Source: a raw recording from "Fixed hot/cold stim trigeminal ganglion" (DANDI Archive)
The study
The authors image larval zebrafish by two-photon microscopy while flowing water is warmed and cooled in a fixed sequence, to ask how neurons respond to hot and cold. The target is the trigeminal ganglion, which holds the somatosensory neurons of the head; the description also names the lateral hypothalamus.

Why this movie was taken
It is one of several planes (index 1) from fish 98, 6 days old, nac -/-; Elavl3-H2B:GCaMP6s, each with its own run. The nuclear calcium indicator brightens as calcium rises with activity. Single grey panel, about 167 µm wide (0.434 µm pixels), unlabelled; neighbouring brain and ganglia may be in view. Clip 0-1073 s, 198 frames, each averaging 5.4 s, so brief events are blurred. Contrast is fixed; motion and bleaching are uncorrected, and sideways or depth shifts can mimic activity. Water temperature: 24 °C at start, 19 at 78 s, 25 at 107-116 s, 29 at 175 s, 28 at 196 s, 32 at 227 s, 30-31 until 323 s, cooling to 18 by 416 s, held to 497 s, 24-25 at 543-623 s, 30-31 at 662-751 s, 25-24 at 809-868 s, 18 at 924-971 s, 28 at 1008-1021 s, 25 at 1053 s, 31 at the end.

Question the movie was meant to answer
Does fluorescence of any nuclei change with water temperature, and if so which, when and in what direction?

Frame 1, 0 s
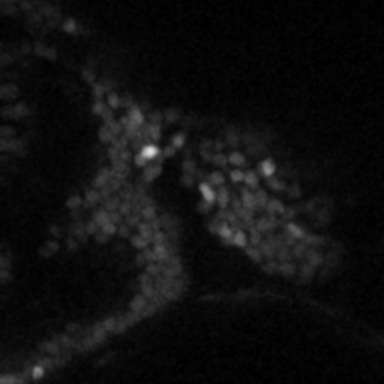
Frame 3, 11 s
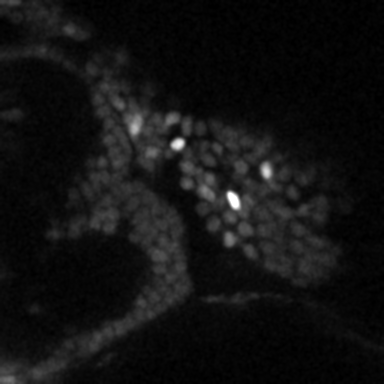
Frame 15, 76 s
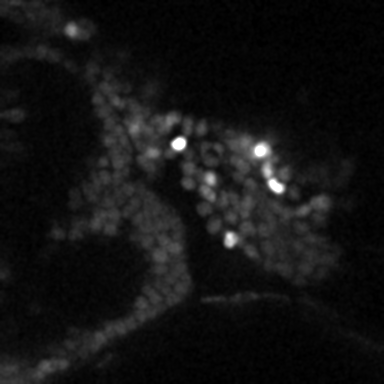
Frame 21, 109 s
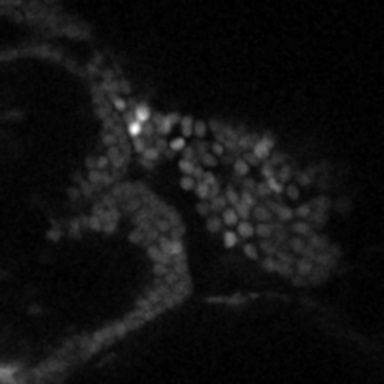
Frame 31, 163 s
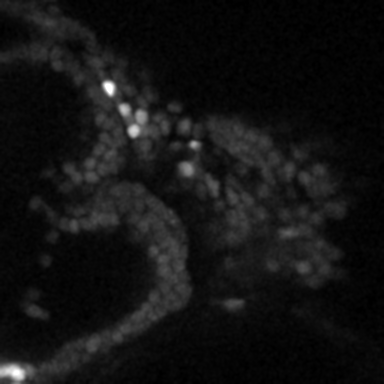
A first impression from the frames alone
Focal depth seems to follow the direction of temperature change, so it can imitate rate-sensitive neurons. Seen: warming brings one extreme plane (163, 550, 1008 s, with the line below the ganglion short or faint), while cooling brings the opposite one (359-425, 822 s). Long holds drift back: 490 s in cold and 610 s at 24-25 °C look intermediate. Inference: the mount or optics respond to temperature change and then relax, much like an adapting sensory neuron. The two adapting classes, outer-row cooling cells and cleft rewarming cells, peak near these opposite extremes. A partial control exists: at 0 s the plane resembles 392 s but the outer row is dim.

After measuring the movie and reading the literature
Focus drifts with water temperature, mimicking adapting neurons
In this recording the imaged slice of tissue slides in depth after the water is warmed or cooled and then creeps back, so many quiet cell nuclei seem to give fading temperature responses, while some strong cooling-related brightening in a few ganglion cells remains when depth is matched.

The question is which trigeminal neurons sense warming or cooling. The reader suspected that the tissue slice itself moves with the stimulus. It does, though not quite as described, and its cause could not be tested: there is no z-stack, red marker or constant-temperature run.

Tissue left of the ganglion orders the main movie's frames along one curved path, as expected of a focal plane sliding through layered nuclei. Two disjoint halves of that tissue agree (rho 0.97), and dropping bright-going pixels changes nothing. Position hardly follows instantaneous rate (R2 0.06) or absolute temperature well (0.47), but follows temperature minus its recent average (R2 0.81; r 0.90, shift-null maximum 0.29). The time constant is loose, 40-160 s. In holds the plane creeps back. The reader's 359 s and 822 s frames are not extremes, and line length is not a valid cue. All five further movies exceed their nulls, three strongly, giving 4 of 6 movies and 2 of 3 fish.

The result can imitate adapting thermoreceptors: 45 of 59 nuclei left of the ganglion correlate with high-passed temperature above their own null, with a median 31% change between depth extremes. A few are active, and residual sideways motion may contribute.

Does this explain away the ganglion responses? Not entirely. In the long cooling, 5 of 5 outer cells are brighter than in cold hold at the same depth, though from four cooling frames. Index 0 agrees in 5 of 5; its mean structure in cooling and cold hold correlates 0.99, but its depth proxy is noisy. Counting every cooling weakens the case: 12 of 20 cell-by-ramp comparisons in the main movie, and 10 of 15 in index 0, are at least 1.5-fold; in the last cooling one outer cell is dimmer than in hold. Cooling and hold also differ in temperature, so rate sensitivity is not shown. Of two cleft cells, one passes in 3 of 5 rewarmings and one in none. Cell c178 is not clearly brighter in any cooling. Variance models often fail to beat their nulls, and removing depth by regression leaves nothing, which is uninformative because depth and stimulus correlate at 0.90.

Averaging over 5.4 s cannot create minute-scale drift, and no projection is involved. Thermal settling of mount or optics is the likely cause, inferred only; movement of the fish or flow pressure remain possible.

The record does not report this and no paper was found. The nearest opened precedent, PMC7318612, shows axial motion altering apparent tuning to running in mice. This is a known kind of artefact in a stimulus-shaped form: a useful caution, not a biological discovery.

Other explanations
A. The 'depth' axis is neural activity (about 3%). For: it is stimulus-locked, and some left nuclei are active. Against: same depth from disjoint tissue halves (rho 0.97) and without bright-going pixels; one-dimensional horseshoe; the line pattern moves too.
B. Temperature dependence of GCaMP brightness alone (about 1%). Against: each frame was normalised, and it should follow T, not its high-pass.
C. Depth follows absolute temperature (about 5% in the main movie). Against: R2 0.47 v 0.81 and relaxation in holds. For, in part: in-plane shift in fish 79 follows T itself (y r -0.88), so sideways motion there is not high-passed.
D. All adapting responses are focus artefacts (about 5%). For: depth alone explains 0.62 (outer3), 0.77 (c178) and 0.68 (cl185) of variance; adding temperature to depth does not beat its shift null in outer1, outer3, outer4 and the persistent cell in the main movie; no main-movie nucleus keeps |r|>0.3 after depth regression, though depth and stimulus are too collinear for this to decide. c178 fails depth matching as a cooling responder in 3 of 4 coolings (50 v 58, 30 v 52, 65 v 59; 77 v 70) with no ramp clearly brighter, and cleft1 fails too. Against: outer-row results in the long cooling, and brightness: inactive pixels stay below 19.5 (99.9th) or 31.6 (99.99th percentile) while outer cells reach 89-94. Brightness alone does not exclude a constantly bright cell entering focus; the depth match does.
E. Temperature-evoked movement or muscle tone of the fish, or flow pressure, causes the shift (about 15%). For: stimulus-locked too. Against: smooth minute-scale relaxation; not excluded.

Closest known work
Nearest opened: PMC7318612 (passages read). Same: several micrometres of z-motion in single-plane two-photon imaging, locked to the variable of interest, alters apparent tuning (running speed in mice). Differs: no temperature, no slow relaxation resembling sensory adaptation. What is left as new is only the particular form: temperature-driven focus with an adapting time course, in this fish preparation.
Not opened, title/abstract only: PMC4536040 (focal shift from refractive-index mismatch); PMC9028424 (focus stability for long bacterial imaging); PMC10423815 and PMC13121368 (larval zebrafish sensory and activity studies), whose abstracts do not mention it. Thermal focus drift is common microscopy knowledge (established knowledge, not tested in the search).

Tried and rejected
Isomap over same-fish planes gave quantised ordering. Unbounded phase correlation failed on index 4; bounded sequential registration replaced it. Line length rejected as depth cue. Variance partition rejected: mostly near shift null. Depth regression rejected: stimulus and depth correlate at 0.90. My first depth-matched test pooled one cooling with reused frame pairs; redone per ramp with unique frames, it weakened the claim about the outer row to 12 of 20 cases.
Could processing create the drift? 5.4 s averaging blurs jitter but cannot create minute-scale motion; the clip is the whole run but for two raw frames, one plane without projection. Saturation is 0.03% of pixels, and outer cells saturate in at most 4 frames, so it only understates peaks. Rigid registration leaves residual distortion, which may add to the 45-of-59 count.

